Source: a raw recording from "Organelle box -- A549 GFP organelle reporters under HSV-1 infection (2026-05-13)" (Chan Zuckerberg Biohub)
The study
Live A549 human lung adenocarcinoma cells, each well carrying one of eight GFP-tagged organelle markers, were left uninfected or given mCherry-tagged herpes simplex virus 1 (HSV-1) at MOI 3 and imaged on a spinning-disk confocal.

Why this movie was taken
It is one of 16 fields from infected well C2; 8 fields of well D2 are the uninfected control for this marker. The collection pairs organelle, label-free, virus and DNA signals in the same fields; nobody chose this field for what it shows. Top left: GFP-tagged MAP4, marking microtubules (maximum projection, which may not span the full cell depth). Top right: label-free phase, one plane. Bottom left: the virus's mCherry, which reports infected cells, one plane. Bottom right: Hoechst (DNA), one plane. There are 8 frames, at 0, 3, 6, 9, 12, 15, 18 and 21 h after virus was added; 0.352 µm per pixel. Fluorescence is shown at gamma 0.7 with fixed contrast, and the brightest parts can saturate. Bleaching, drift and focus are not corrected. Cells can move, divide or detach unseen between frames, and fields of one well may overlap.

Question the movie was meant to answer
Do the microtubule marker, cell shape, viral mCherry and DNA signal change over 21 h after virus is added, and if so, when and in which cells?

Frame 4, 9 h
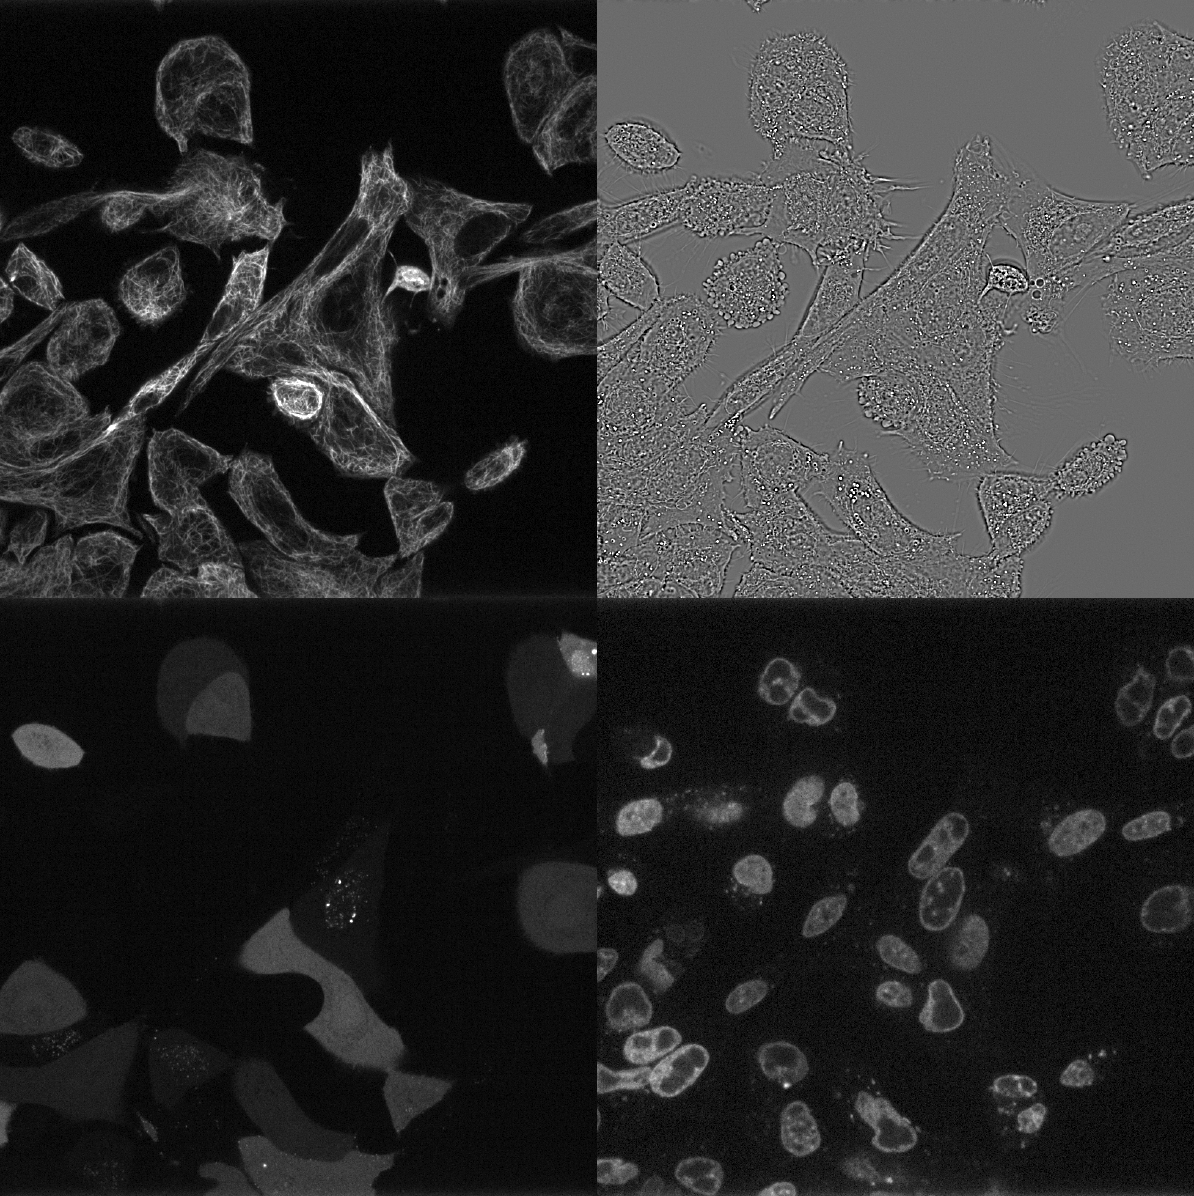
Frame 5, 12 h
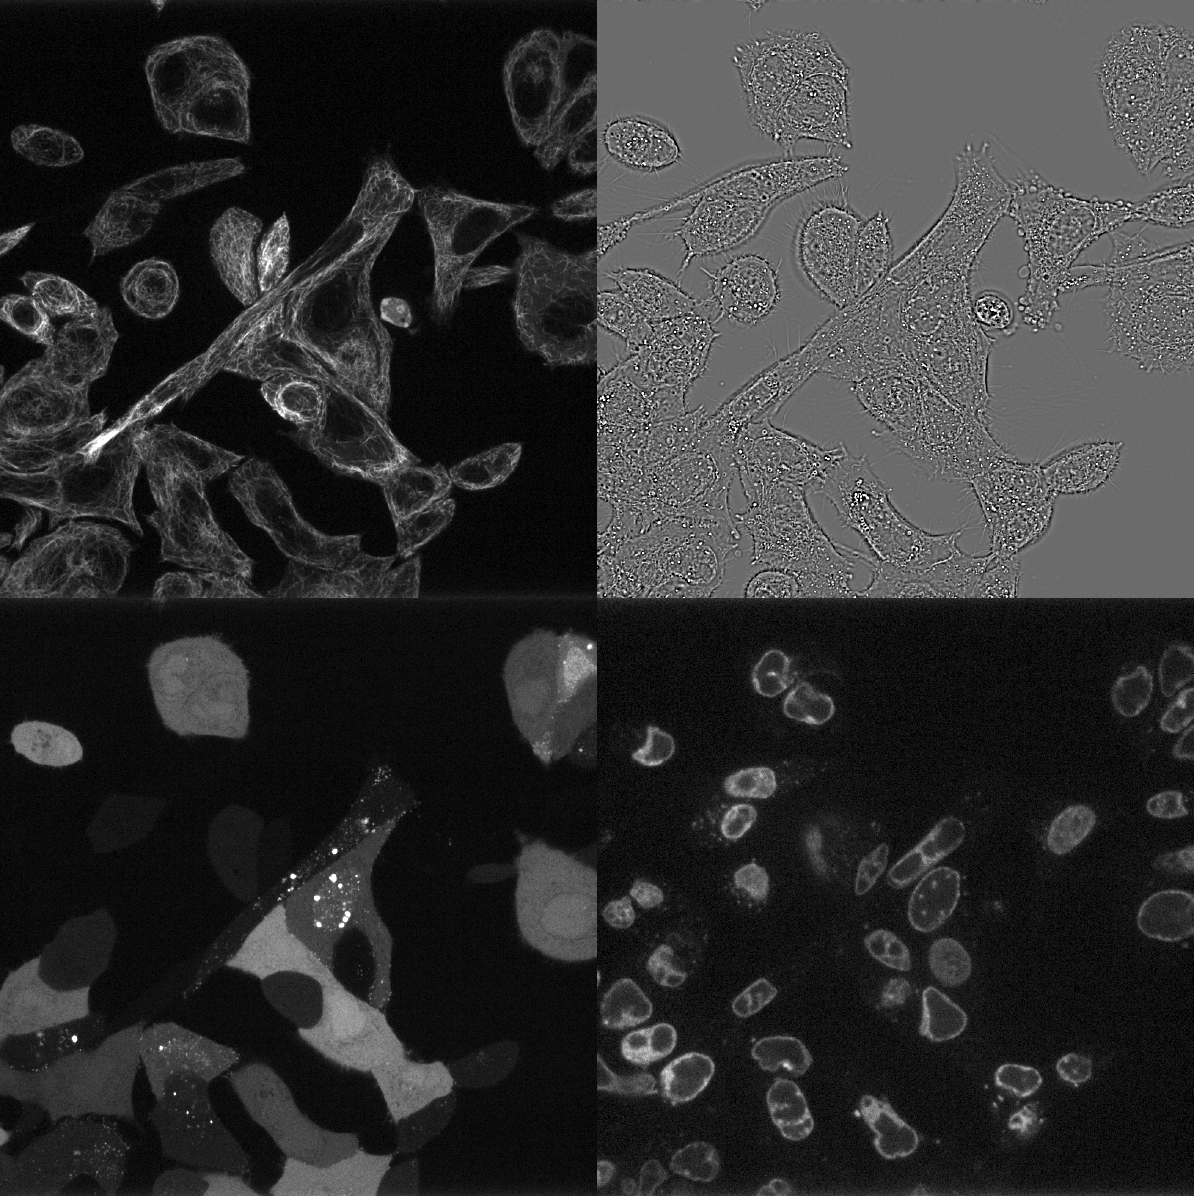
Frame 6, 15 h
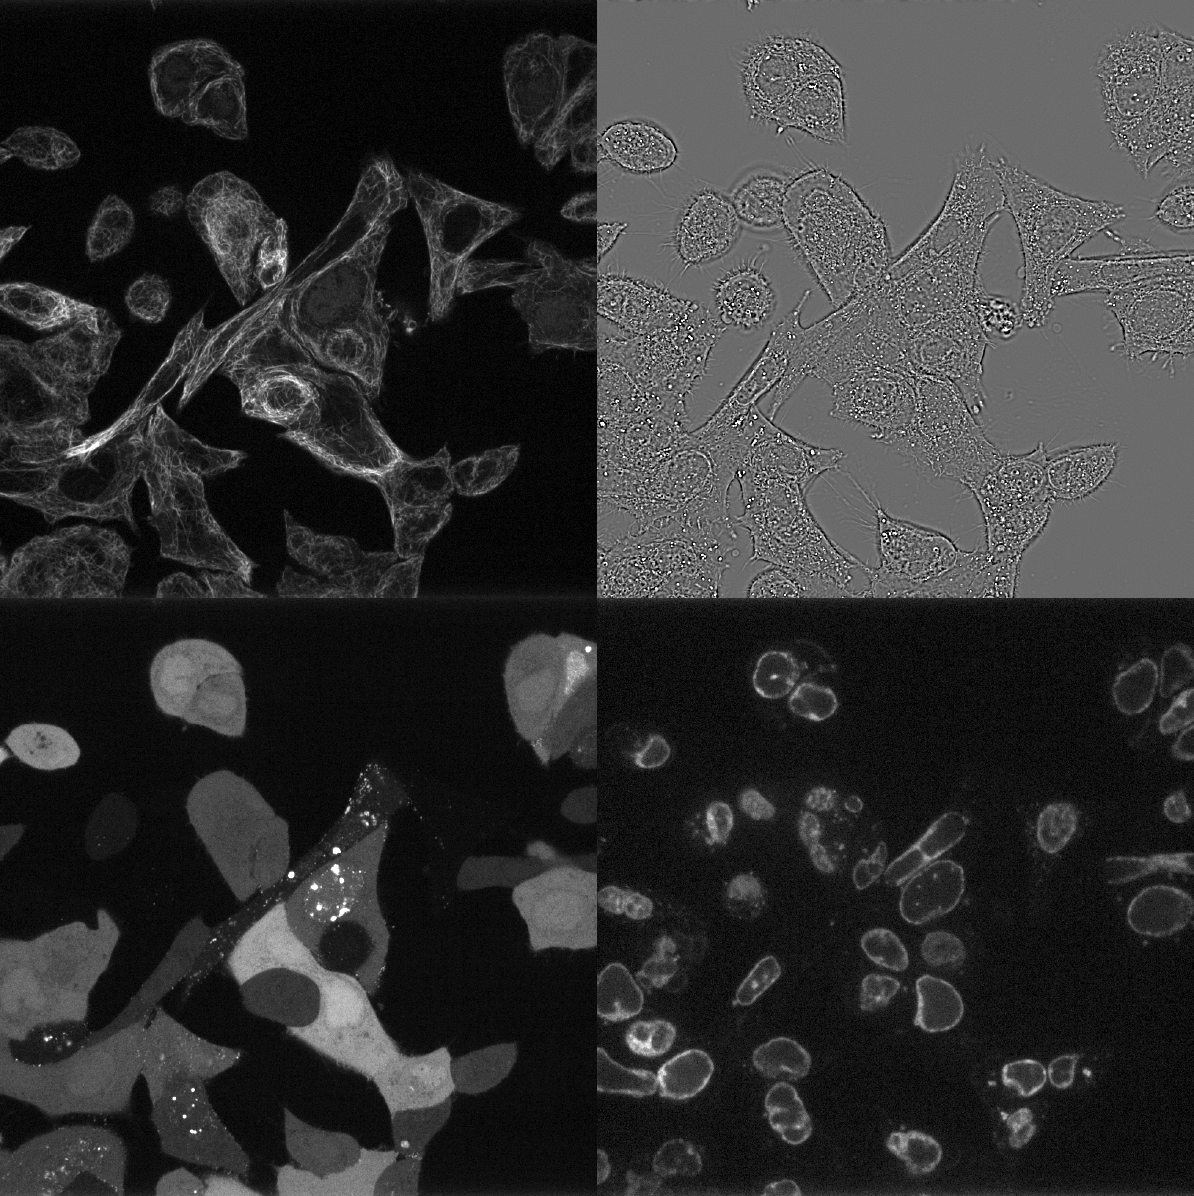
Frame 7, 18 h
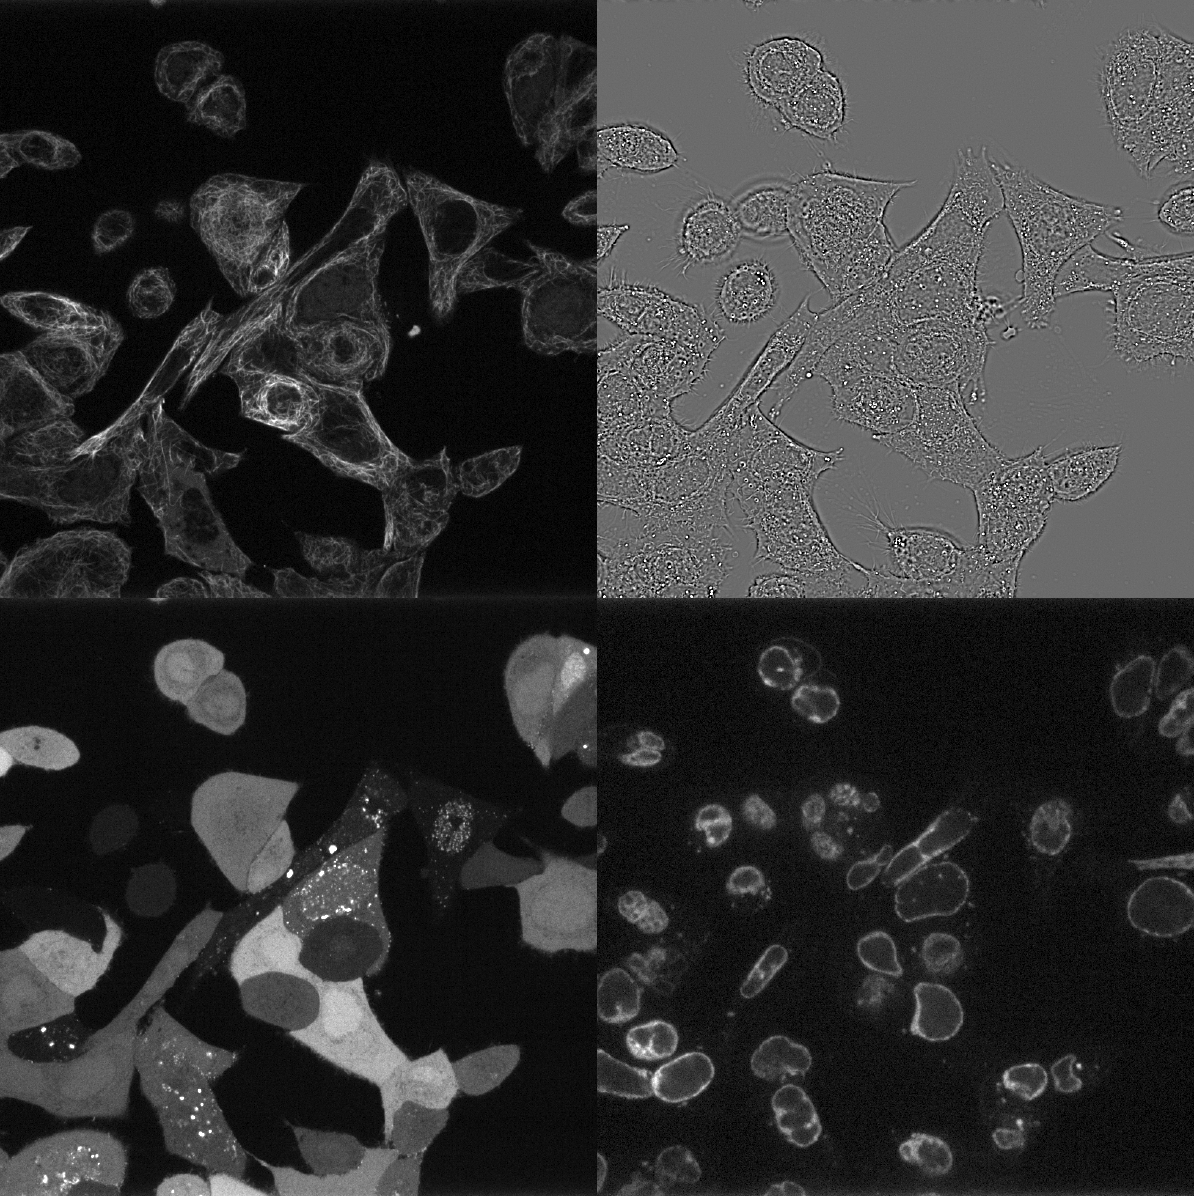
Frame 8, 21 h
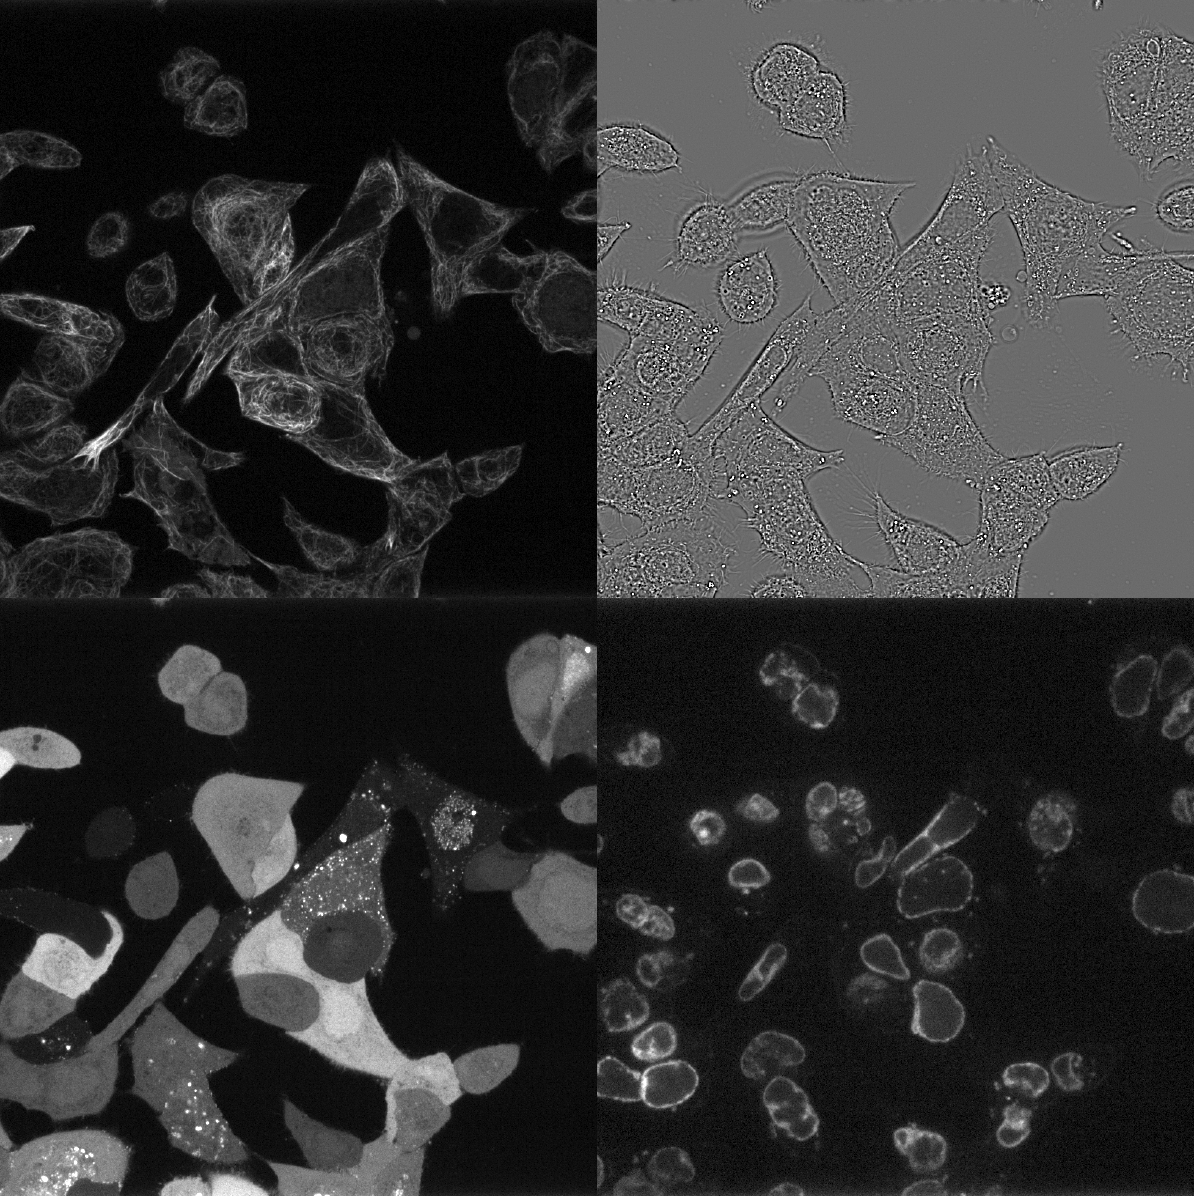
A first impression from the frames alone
GFP-MAP4 haze fills two infected nuclei that earlier excluded the marker. Seen: both nuclei look empty of MAP4 at 12 h and hold a smooth, sharply bounded haze at 15 h, about fourfold and threefold higher. In the central cell it persists to 21 h, while cytoplasmic filaments remain and the reporter-dark triangular cell's nucleus stays dark. Established: MAP4 is largely a cytoplasmic, microtubule-bound protein in interphase. Inference: the nuclear barrier has become leaky, MAP4 is imported after leaving microtubules, or a cleaved GFP-bearing fragment diffuses in. Selective entry in a few infected nuclei could mark a late stage that chromatin rims alone do not reveal. The GFP is a projection, so cytoplasm above or below the nucleus could contribute.

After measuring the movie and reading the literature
Microtubule marker fills some late herpes-infected nuclei
At 21 h of herpes simplex infection, 8 of 90 sampled infected-well nuclei, against 0 of 95 uninfected ones, were filled by a microtubule-binding protein normally kept out, and in a cell that had fused with its neighbour one nucleus filled while the adjoining one stayed dark.

Two tests this claim needs could not be run here: single GFP planes through the nucleus, and a size-marker or lamin test of the barrier. The filling is therefore seen; its cause is not.

MAP4 binds microtubules and is normally kept out of interphase nuclei (established), which appear as dark holes in uninfected fields. In the infected field the central nucleus rises from 13 to 74 between 12 and 15 h, the right-hand one from 16 to 61 and a third from 13 to 47, and all stay raised to 21 h. The reader was right, and counted too few. In the same frames the triangular cell's nucleus and the nucleus with the strongest mCherry of those followed stay dark, so a global focus change does not explain the step.

At 21 h, clear smooth haze filled 8 of 90 sampled nuclei in four infected fields and 0 of 95 in two controls. All infected fields come from one well, the scoring was not truly blind, and five infected nuclei were equivocal. Hazy nuclei have somewhat more mCherry than the rest but are not larger; 48 of 90 nuclei lie in their mCherry range, so most nuclei with that much reporter are not hazy.

The most informative cell is in C_2_4. Two cells, separate in GFP at 15 h, share one even mCherry cytoplasm by 18 h. At 21 h one nucleus holds GFP at 91 (10 at 18 h) while its neighbour reads 21-25. A small fragment diffusing everywhere, or a change in the whole cell's GFP, should reach both nuclei. The event looks local to a nucleus, though this is one cell.

I favour loss of the barrier of single nuclei, about 55%. HSV-1 is known to dilate nuclear pores up to 400 nm at 16 h (PMC6584977). Against it, nuclear GFP in the fused cell exceeds its cytoplasm (91 against 54-79), which passive leakage alone would not give, and the mCherry ratio across the rim does not collapse at the step, once even rising. Release from microtubules with import or retention remains open at about 23%.

The GFP is a projection, so cytoplasm above or below could add to the haze. Its smoothness, rim-bounded edge and holes argue otherwise, but texture correlation supported an intranuclear signal clearly in only one nucleus and frame.

The record reports none of this, and ten searches found no paper on MAP4 entering HSV-1 infected nuclei.

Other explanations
1. Release from microtubules followed by import, failed export or nuclear binding; about 23%. For: nuclear GFP above cytoplasm and thinner filaments in the fused cell. Against: its neighbouring nucleus stays dark; filaments persist in central and right cells. Nuclei of different infection stage could still differ in transport. Untested.
2. Small GFP fragment diffusing in; about 10%. Against: in the fused cell a freely diffusing fragment should reach both nuclei, and does not. One cell only; no blot.
3. Projection or z-coverage effect (cytoplasm above or below the nucleus); about 10%. The projection could have produced part of the haze. Against: smooth and rim-bounded, with dark nuclei in the same frame and even in the same cytoplasm. Needs single planes; unavailable.
4. mCherry bleed-through; about 2%. Hazy nuclei do have higher mCherry than other infected-field nuclei (p = 0.02), which speaks for it, but 48 of 90 nuclei fall in their mCherry range and only 8 are hazy, and in the fused cell the brighter-mCherry nucleus is dark.
5. Mitosis explains the control hits, not nuclei with intact Hoechst rims for 6 h.

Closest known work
Nearest: PMC6584977 (opened, passages). HSV-1 in Vero cells, electron microscopy: nuclear pores dilate up to 400 nm at 16 h, aided by Us3, with envelope impairment. Same: timing and a damaged barrier. What is left as new: live, nucleus-by-nucleus filling by a host cytoplasmic microtubule protein, including two nuclei of one fused cell behaving differently; not in the passages read.
PMC5378911 (opened, passages): enlarged HSV-1 nuclei with gaps in marginated chromatin; no protein entry in the passages read.
PMC2882321 (opened, passages): ICP0 dismantles microtubules, a possible source of free MAP4; no MAP4 in the passages read.
PMC6451007 (opened, passages): tubulin collects in nuclei when CRM1 export is blocked; no infection, different protein; makes rival 1 plausible.
PMC12204162 (opened, passages): HSV-1 brings host chaperones into nuclei, peaking at 8 h; no MAP4 passage returned.
PMC5176320, PMC10714511 (search abstracts only).

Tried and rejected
A score on whole eroded nuclei failed its positive control and was dropped. A disk score flagged dark early nuclei beside bright cytoplasm; adding contrast helped but it missed central at 18-21 h, so shuffled tiles were scored by eye. Linking nuclei between frames gave too few links (9 infected, 12 to 15 h) and no difference: steps of at least 2.5-fold in 1 of 9 infected and 1 of 21 control links. The texture correlation mostly failed to place GFP inside nuclei. Nuclear size does not separate hazy nuclei. Ten literature searches used.

